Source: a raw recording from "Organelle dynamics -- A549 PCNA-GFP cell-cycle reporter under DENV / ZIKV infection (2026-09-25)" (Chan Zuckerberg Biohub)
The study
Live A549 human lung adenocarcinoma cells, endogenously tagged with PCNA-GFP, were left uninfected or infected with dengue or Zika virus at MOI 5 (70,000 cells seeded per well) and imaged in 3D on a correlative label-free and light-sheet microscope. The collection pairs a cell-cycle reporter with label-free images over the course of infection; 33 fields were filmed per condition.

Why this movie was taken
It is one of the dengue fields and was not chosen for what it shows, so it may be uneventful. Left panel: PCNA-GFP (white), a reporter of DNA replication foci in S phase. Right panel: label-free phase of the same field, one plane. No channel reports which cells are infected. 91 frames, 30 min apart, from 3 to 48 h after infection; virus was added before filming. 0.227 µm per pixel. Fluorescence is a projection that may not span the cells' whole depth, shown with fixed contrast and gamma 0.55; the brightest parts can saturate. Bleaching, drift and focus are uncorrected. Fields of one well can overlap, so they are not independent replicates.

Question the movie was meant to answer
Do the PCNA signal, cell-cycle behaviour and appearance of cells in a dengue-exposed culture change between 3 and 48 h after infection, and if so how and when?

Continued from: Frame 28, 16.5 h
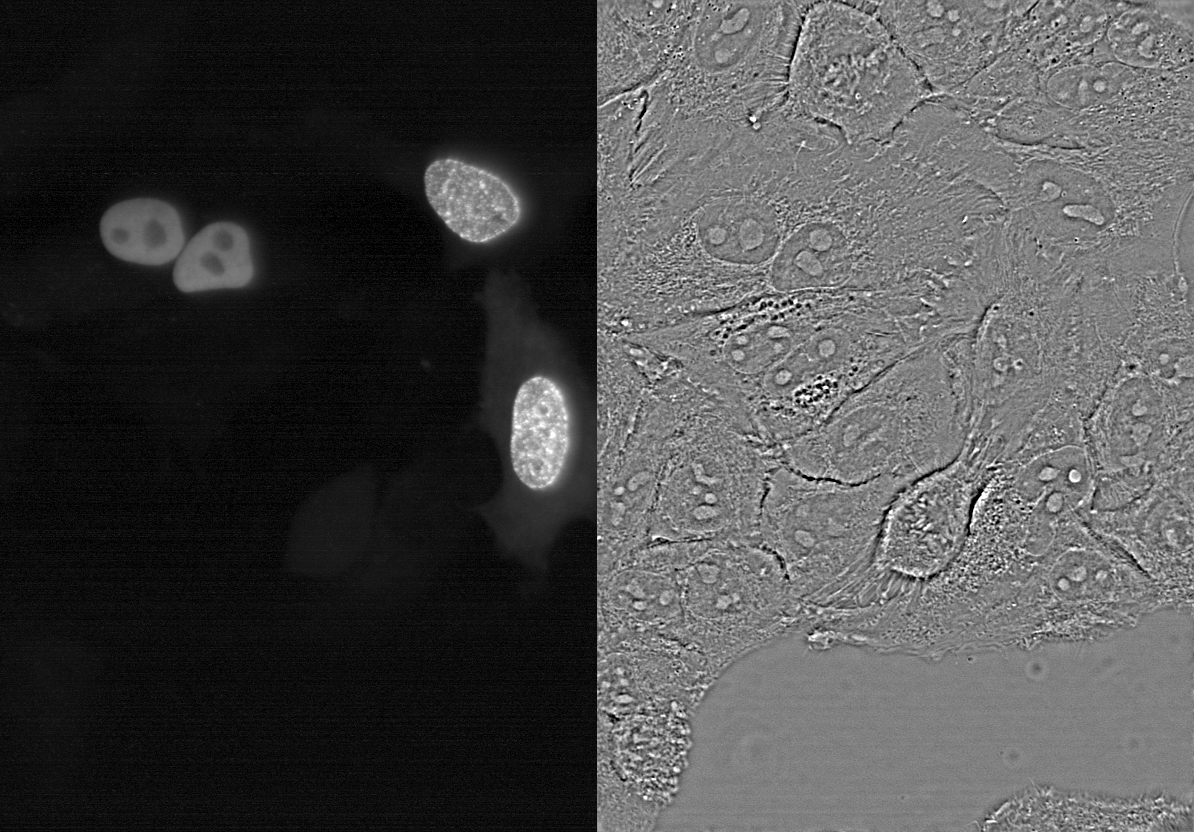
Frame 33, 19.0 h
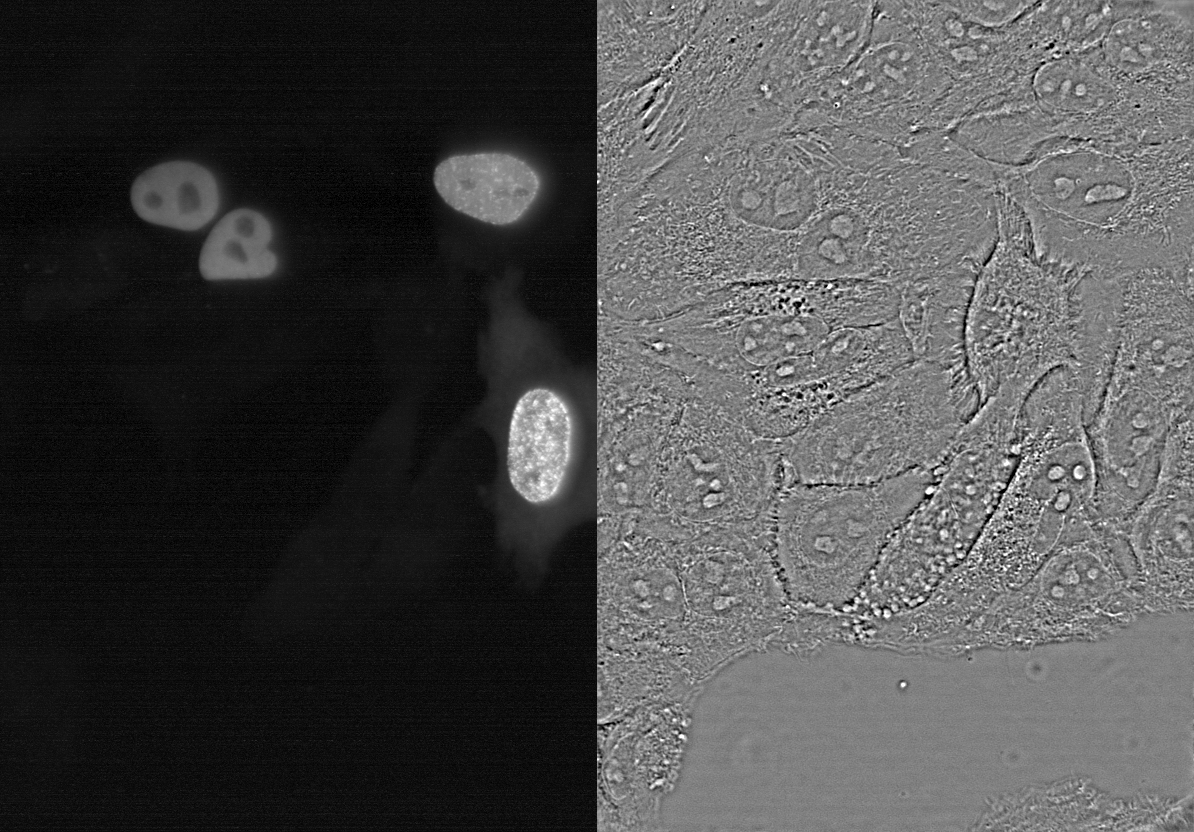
Cells are still completing mitosis. The contracted cell near the lower border separates into two rounded bodies by 17.0 h, with its weak GFP split between them, which settles this as division rather than early death. By 17.5 h the bodies have respread into elongated, droplet-rich cytoplasm. The top cell flattens over the same period, and nuclei with several nucleoli lie there by 17.5 h, so it has probably divided too. By 19.0 h a flat cell right of centre has contracted onto retraction fibres, probably entering mitosis.

The upper S-phase nucleus keeps its foci through 18.5 h, then at 19.0 h most interior foci fade into a smoother signal, nucleolar voids reappear and only some rim foci remain. PCNA is probably leaving DNA, about 10.5 h after entry, though a single frame cannot exclude a focal change. The loss comes early in the sequence: the nucleus goes straight from a mid-S mesh with rim foci, whereas nuclei in uninfected fields first pass through an hour or more of a few very bright, coarse late-S foci. Its neighbour still has dense foci, so their pace may be diverging. The paired nuclei stay smooth, one becoming more notched. No culture-wide arrest appears.

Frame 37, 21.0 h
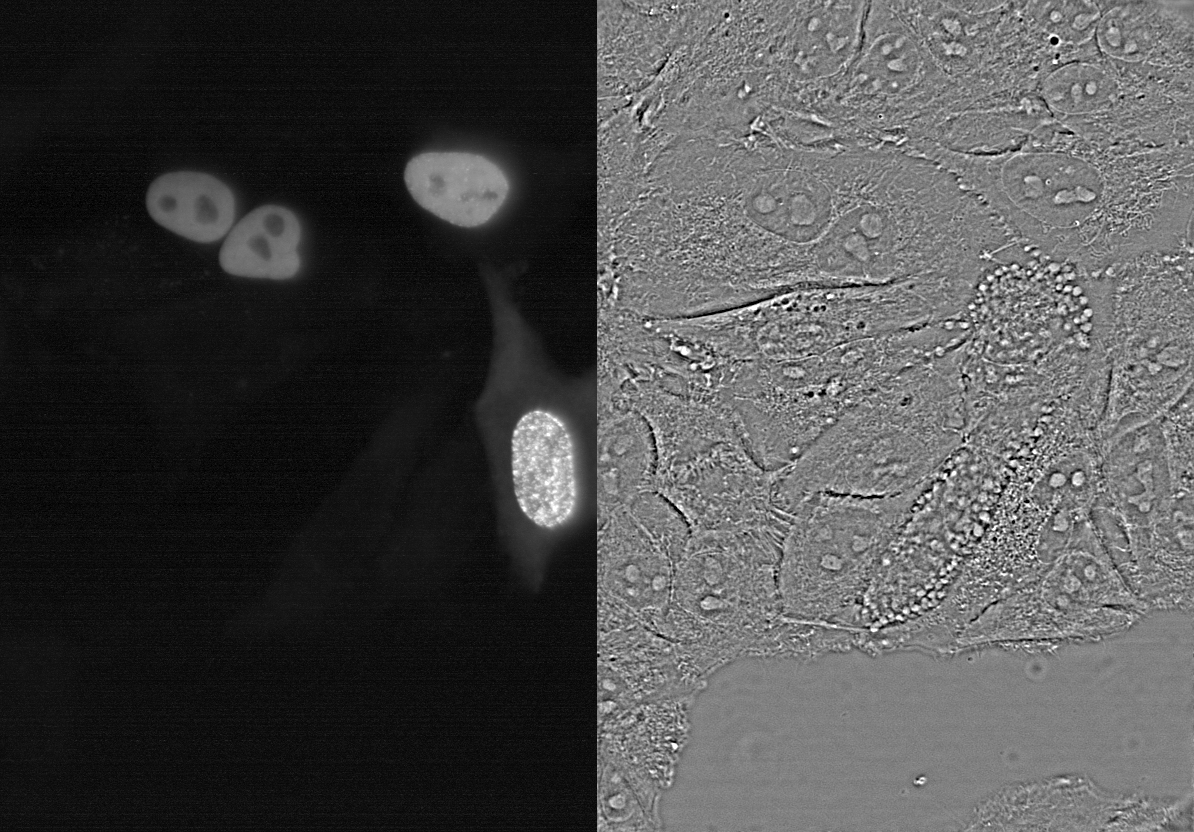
The upper PCNA-positive cell has stopped replicating, perhaps before finishing. The focus loss suspected at 19.0 h continues: only faint specks remain at 19.5 h, and from 20.0 h PCNA is nearly uniform around the nucleolar voids. Sharp neighbouring nuclei argue against a focal artefact, and clamp unloading would explain the change. Its foci lasted about 10.5 h, against about 14.5 h in an uninfected nucleus followed from start to end, and the coarse, bright foci of late S phase never appeared. Its smooth state may therefore be G2 or a halted S phase with late chromatin uncopied; PCNA cannot tell these apart. Its neighbour still holds dense interior and rim foci at 21.0 h, so the two started almost together but have diverged.

The contracted cell right of centre becomes round by 19.5 h and has probably divided by 20.0 h, when two granular bodies lie along its axis. They respread as droplet-studded cytoplasm, although the lower body's boundary with the adjoining droplet-rich cell is unclear.

The paired nuclei have stayed smooth for 18 h, which favours prolonged G1 or arrest over an ordinary G2. One uninfected nucleus stayed smooth for about 28 h and still entered S phase, so this is not evidence of a dengue effect.

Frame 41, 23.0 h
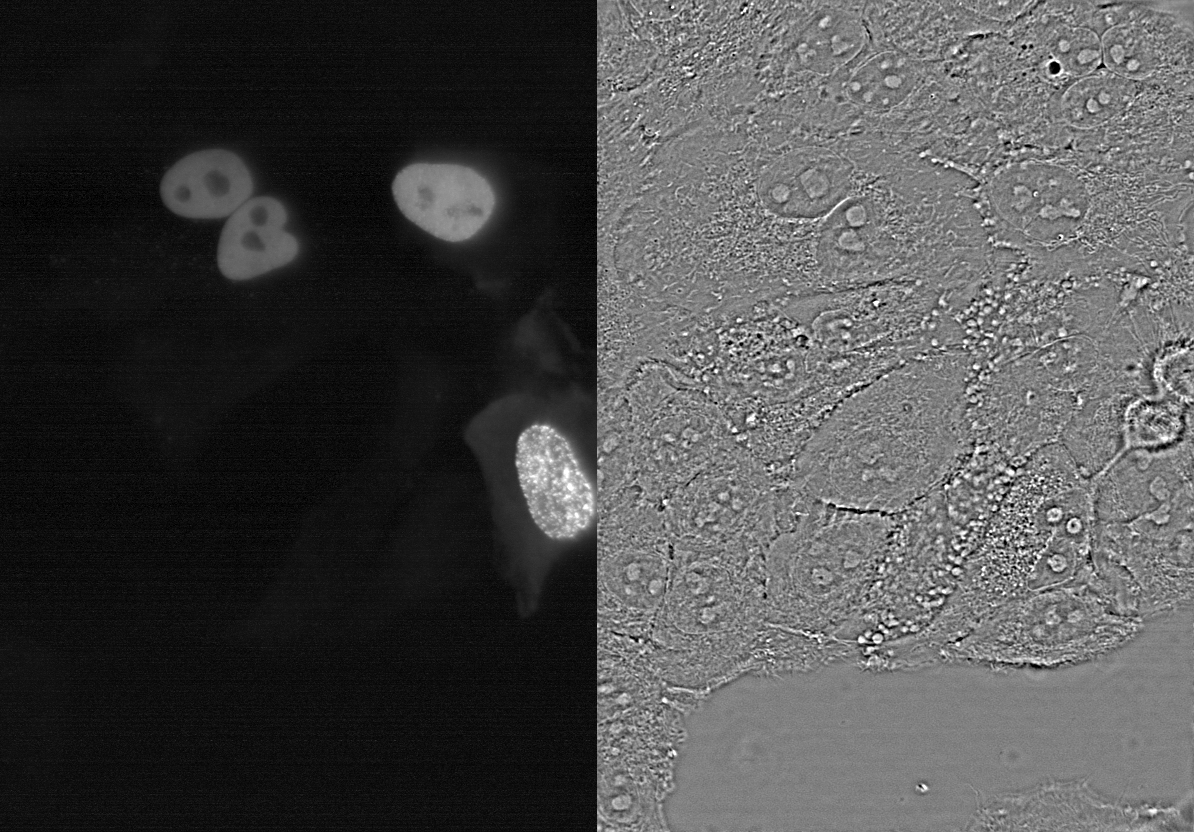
Cells are still dividing at 23 h. The cell just below the paired nuclei is flat at 21.0 h, a sphere at 21.5 h and an elongated, droplet-rich body at 22.0 h. It then respreads, and nuclei with nucleoli lie there by 23.0 h. Division is likely, though separation of two daughters was not resolved. At the right edge, two rounded bodies with retraction fibres appear at 23.0 h; they are probably daughters in or just after cytokinesis, although early death remains possible until they respread.

The lagging PCNA-positive cell still carries foci about 14.5 h after entry, but it seems to be stalling rather than advancing. The contrast of its foci has been almost flat since about 17 h, with a dense interior pattern and a bright rim, and the few very bright foci of late S phase have not emerged. Meanwhile its nucleus has enlarged and its total PCNA has roughly doubled since S-phase entry, which did not happen in its neighbour. Its upper process thins and withdraws as the cell becomes more compact. The neighbour stays smooth and has not entered mitosis.

Slow or stalled forks, from replication stress or a shortage of replication factors, could explain this; PCNA cannot tie it to dengue.

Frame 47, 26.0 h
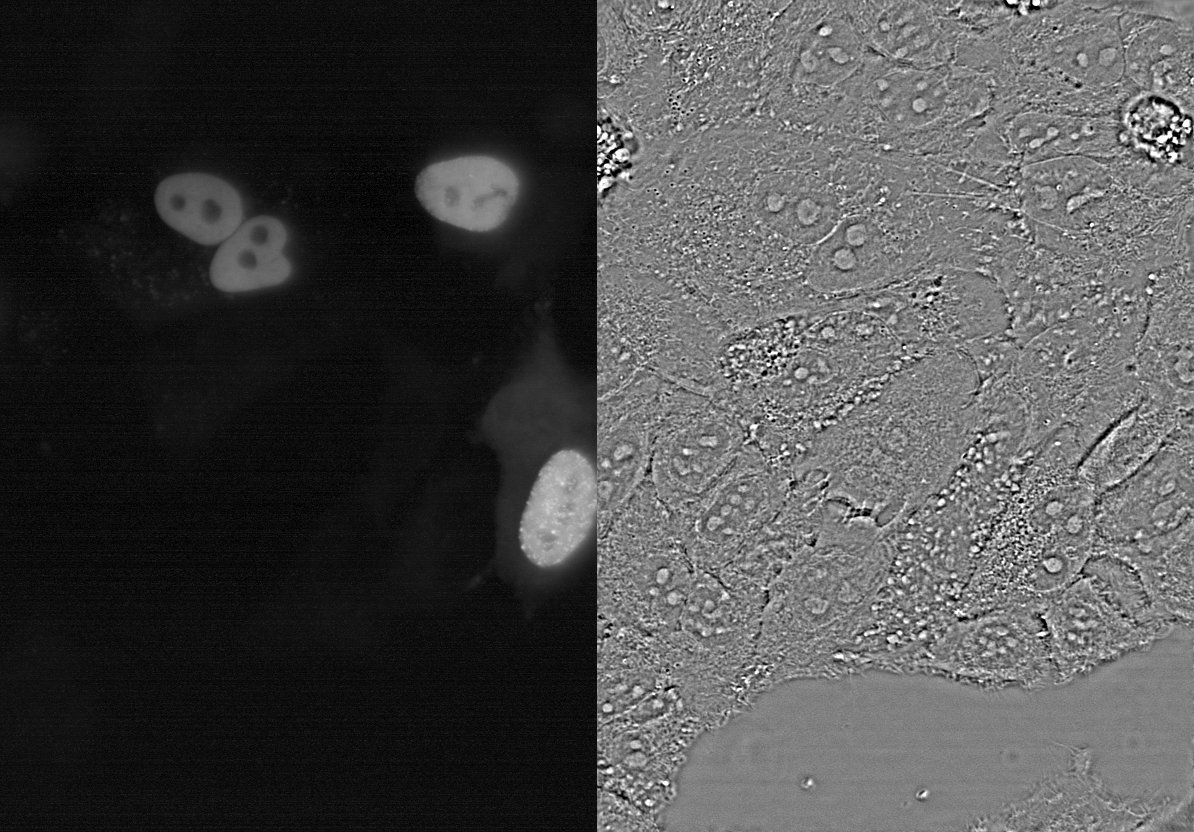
Cells are now dying while others still divide. At 23.5 h a cell at the upper right is a broad cluster of blebs, which shrinks into a dense, granular remnant by 24.5 h and never respreads. A second follows at the left edge from 25.0 h, and a third is just visible at the top at 26.0 h. Blebbing and shrinkage suggest apoptosis, though arrival of floating remnants is possible. Dengue is a plausible cause, but background death cannot be excluded.

At the lower border, a flat cell becomes two spheres by 25.0 h, and both have respread by 26.0 h. The right-edge pair also flattens, supporting division rather than death.

The lagging PCNA-positive cell is now losing its foci too, about 17 h after entry: they fade steadily from 25.0 h and nucleolar voids return, after a transient blur at 24.0 h that recovered. As in its neighbour, the foci dim where they are instead of gathering into the coarse, bright sites of late S phase, so replication may be shutting down rather than finishing. The neighbour remains smooth. Faint puncta accumulate in the cytoplasm beside the still-smooth paired nuclei, perhaps lysosomal autofluorescence; they are not replication foci.

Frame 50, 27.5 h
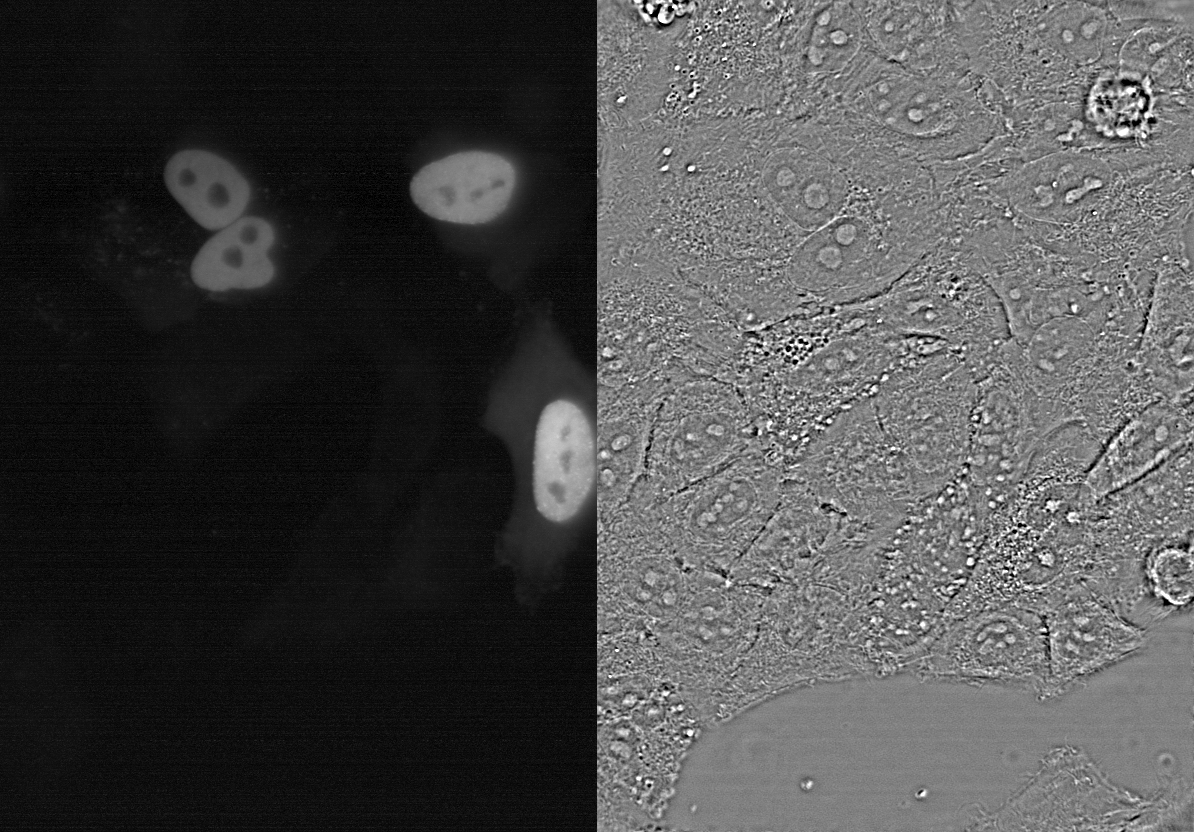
The lagging PCNA-positive cell has now lost its replication foci. The last ones fade between 26.0 and 26.5 h, nucleolar voids reopen, and by 27.5 h PCNA is nearly uniform apart from faint specks, so clamps have largely left the DNA. Foci lasted about 17.5–18 h, against about 10.5 h in its neighbour, yet neither nucleus showed the few bright, coarse foci seen before the end of S phase in uninfected fields. The cell may be in G2, or may have stopped with late-replicating chromatin unfinished. The neighbour has stayed smooth and undivided for about 8 h. Uninfected cells entered mitosis about 1.5–7 h after their foci vanished, so it is already late.

A non-reporter cell in the middle of the sheet divides quickly. At 26.0 h it is flat with an indistinct nucleus; by 26.5 h it has contracted onto retraction fibres around a central bar, probably the metaphase plate. It is flat by 27.0 h, and two adjoining granular bodies with a border between them at 27.5 h are probably its daughters.

At the right edge, another cell rounds by 27.5 h; mitosis or early death is possible. The upper-right remnant never respreads, supporting death.

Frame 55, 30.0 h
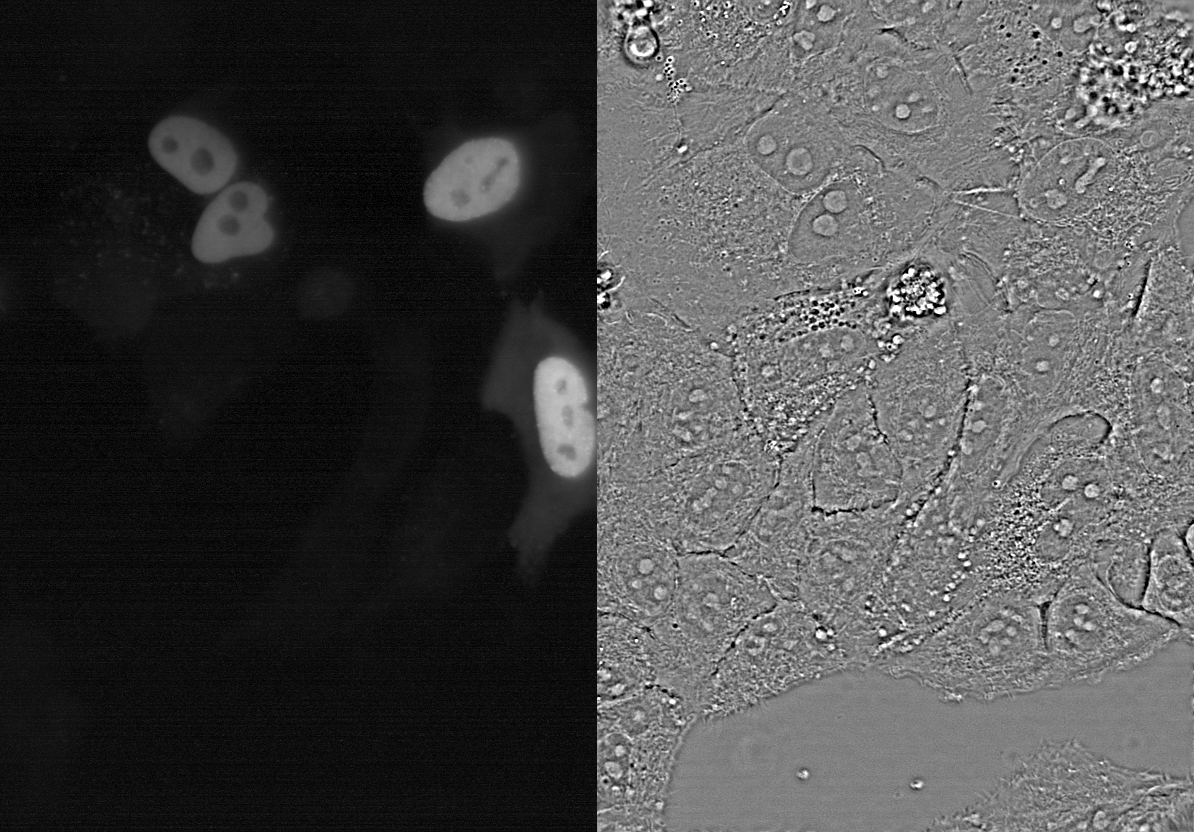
Death continues alongside division. A cell among the droplet-rich cells below the paired nuclei is flat through 28.5 h, becomes a cluster of blebs by 29.0 h and shrinks to a dense granular body by 29.5 h, where it stays. Its collapse within a previously flat cell favours death in place, probably apoptosis, over an arriving remnant. A faint round GFP signal there may be weak PCNA-GFP concentrated by shrinkage, or autofluorescence. At the upper right, the remnant becomes a much broader granular mass by 30.0 h, so a neighbour has probably died beside it, though gathered debris is possible.

At the lower border, a cell contracts onto retraction fibres at 28.5 h with bar-like internal structures, probably mitotic chromosomes, and is flat by 29.0 h; division is likely. The right-edge rounded cell also respreads, favouring mitosis over death.

Both PCNA-positive nuclei that lost their foci remain smooth and undivided, the first for nearly 11 h, longer than the 1.5–7 h seen between focus loss and mitosis in uninfected cells. Deaths are accumulating, but dengue's contribution remains unknown.

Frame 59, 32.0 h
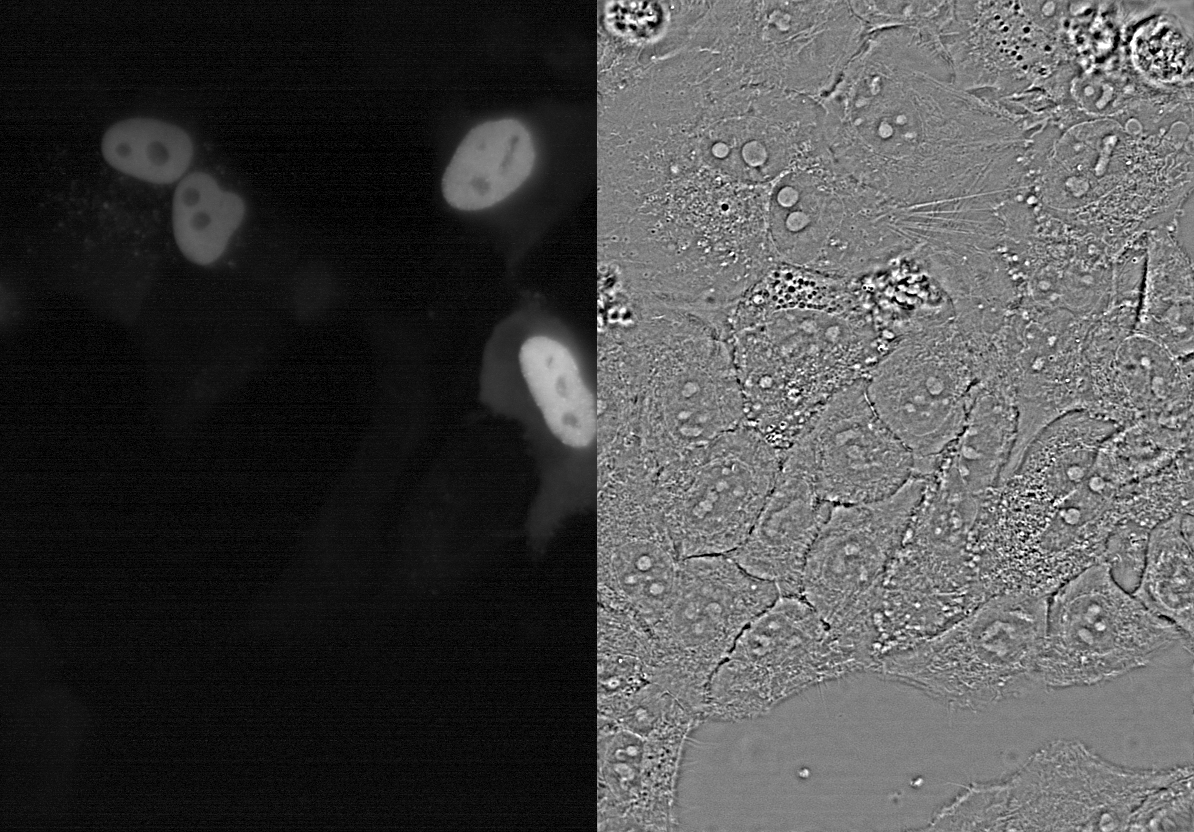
Death is now spreading along the sheet's upper edge. A cell at the upper left becomes a broad cluster of blebs by 30.5 h, draws into the corner by 31.0 h and is a compact granular body by 32.0 h, the same sequence as the earlier probable apoptoses, although some rounded debris was already there. At the upper right, the broad mass resolves into two separate dense bodies that stay rounded, which supports the suggestion of a second dying cell beside the first remnant. The remnant below the paired nuclei loosens into irregular granules, probably breaking down or being taken up by neighbours.

No clear division is seen in these two hours, too short a gap to infer arrest. Both PCNA-positive nuclei without foci stay smooth and undivided, the first for nearly 13 h, so it is probably blocked before mitosis. The still-smooth paired nuclei shift away from straight fibres, probably retraction or stress fibres, as their cell migrates. Dengue's role remains untested.

